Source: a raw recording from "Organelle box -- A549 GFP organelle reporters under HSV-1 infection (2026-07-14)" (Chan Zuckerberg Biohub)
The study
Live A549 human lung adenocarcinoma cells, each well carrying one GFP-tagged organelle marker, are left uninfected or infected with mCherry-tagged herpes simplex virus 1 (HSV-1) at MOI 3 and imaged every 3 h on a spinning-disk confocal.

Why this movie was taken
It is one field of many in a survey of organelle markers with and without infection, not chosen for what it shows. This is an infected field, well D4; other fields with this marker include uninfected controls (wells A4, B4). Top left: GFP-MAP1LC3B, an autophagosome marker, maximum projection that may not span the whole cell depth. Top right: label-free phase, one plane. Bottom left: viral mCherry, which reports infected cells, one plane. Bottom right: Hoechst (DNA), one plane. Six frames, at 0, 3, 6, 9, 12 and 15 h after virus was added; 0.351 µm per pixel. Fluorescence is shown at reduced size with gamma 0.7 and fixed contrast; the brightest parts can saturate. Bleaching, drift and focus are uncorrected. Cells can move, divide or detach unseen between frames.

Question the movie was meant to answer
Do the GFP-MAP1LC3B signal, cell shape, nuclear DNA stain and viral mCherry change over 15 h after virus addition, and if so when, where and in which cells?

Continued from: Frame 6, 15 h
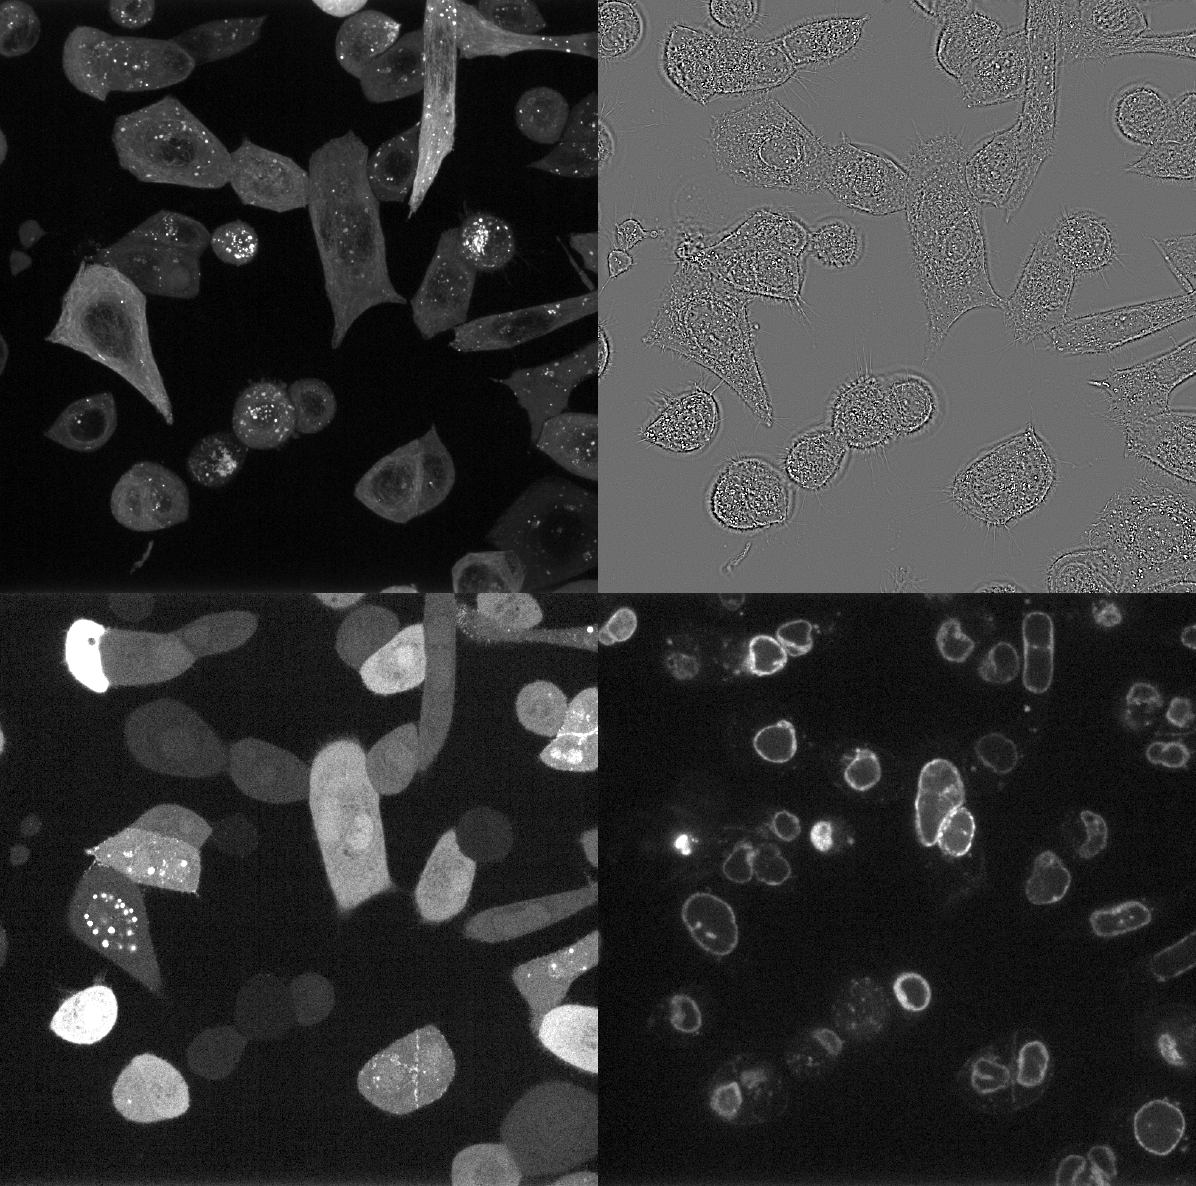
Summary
HSV-1 takes over these A549 cells asynchronously, reshaping nuclei while the LC3B pool shifts. At 0 h the cells are mostly spread, with textured chromatin, LC3B puncta or filaments, and no viral mCherry. By 3 h many cells have contracted, two are clearly but faintly mCherry-positive, and some nuclei have dim interiors inside thin Hoechst rims. About ten cells are clearly positive at 6 h, about twenty at 9 h and nearly all by 15 h. In the large central cell, chromatin strands partition the nucleus at 9 h and have mostly gone by 12 h, as expected if replication compartments enlarge and merge; a spindle cell's dividing strand persists to 15 h. The central cell gains LC3B puncta by 6 h, keeps many at 9 h and loses most by 12 h. HSV-1 ICP34.5 and Us3 bind Beclin 1 and can suppress autophagy [PMC9655901], which could explain the later loss. One blebbing cell with condensed DNA at 3 h most likely divided: two small cells lie there at 6 h, respread by 9 h and become infected. A small clumped DNA body present from 0 h is probably an older dead remnant.

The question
All four readouts change. Cell cover falls from about 70% to 39% of the field by 6 h, then changes little. In two uninfected fields, one from each control well, cells spread instead (about 45% to 70%) and mCherry stays at background. A field in another infected well also contracts, mostly before its mCherry appears. Contraction thus goes with infection and can precede the reporter. Rimmed nuclei appear by 3 h and make up roughly 35–45% of measured nuclei from 6 h, against 0–7% in the uninfected fields. New cells light up mainly between 3 and 12 h, while total mCherry climbs through 15 h. LC3B puncta become denser per cell area, unlike in uninfected fields, but their total number stays similar as cells shrink, so compaction explains much of this. Puncta are sparser in cells with more mCherry at 12 h, not at 9 h and only weakly at 15 h. A second field of this well agrees at 12 h, but one from the other infected well does not. Suppression with advancing infection is therefore possible but not general, and LC3B alone cannot separate autophagosome formation from clearance.

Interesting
1. Viral mCherry forms large foci inside nuclei of some cells instead of mainly diffuse signal. One binucleate cell has them from 6 h; a filament-bearing cell has them by 12 h, many in a ring just inside the Hoechst rim at 15 h. They could be capsid assemblies or aggregates of tagged protein. Nuclear location is fairly sure, identity is not. Identifying the fusion, then staining for ICP8 and capsid protein VP5, would test this.

2. mCherry concentrates along borders between some positive neighbours (9–15 h). This could be viral protein or virions sent to junctions for cell-to-cell spread. The pattern is clear and its meaning uncertain. Electron microscopy, or imaging with a gE-null virus, would help.

3. The large central cell shows one nucleus at 0 and 3 h but two from 6 h, both within one mCherry-positive outline. A small neighbour that touched it at 3 h, with a rimmed nucleus and barely detectable mCherry, is then no longer separate. Virus-induced fusion is possible and would explain the second, already rimmed nucleus. Detachment of the neighbour with a nucleus earlier out of plane is an alternative, so confidence is low to moderate. A membrane marker, z-stacks and faster imaging, plus mixed differently labelled cells, would decide.

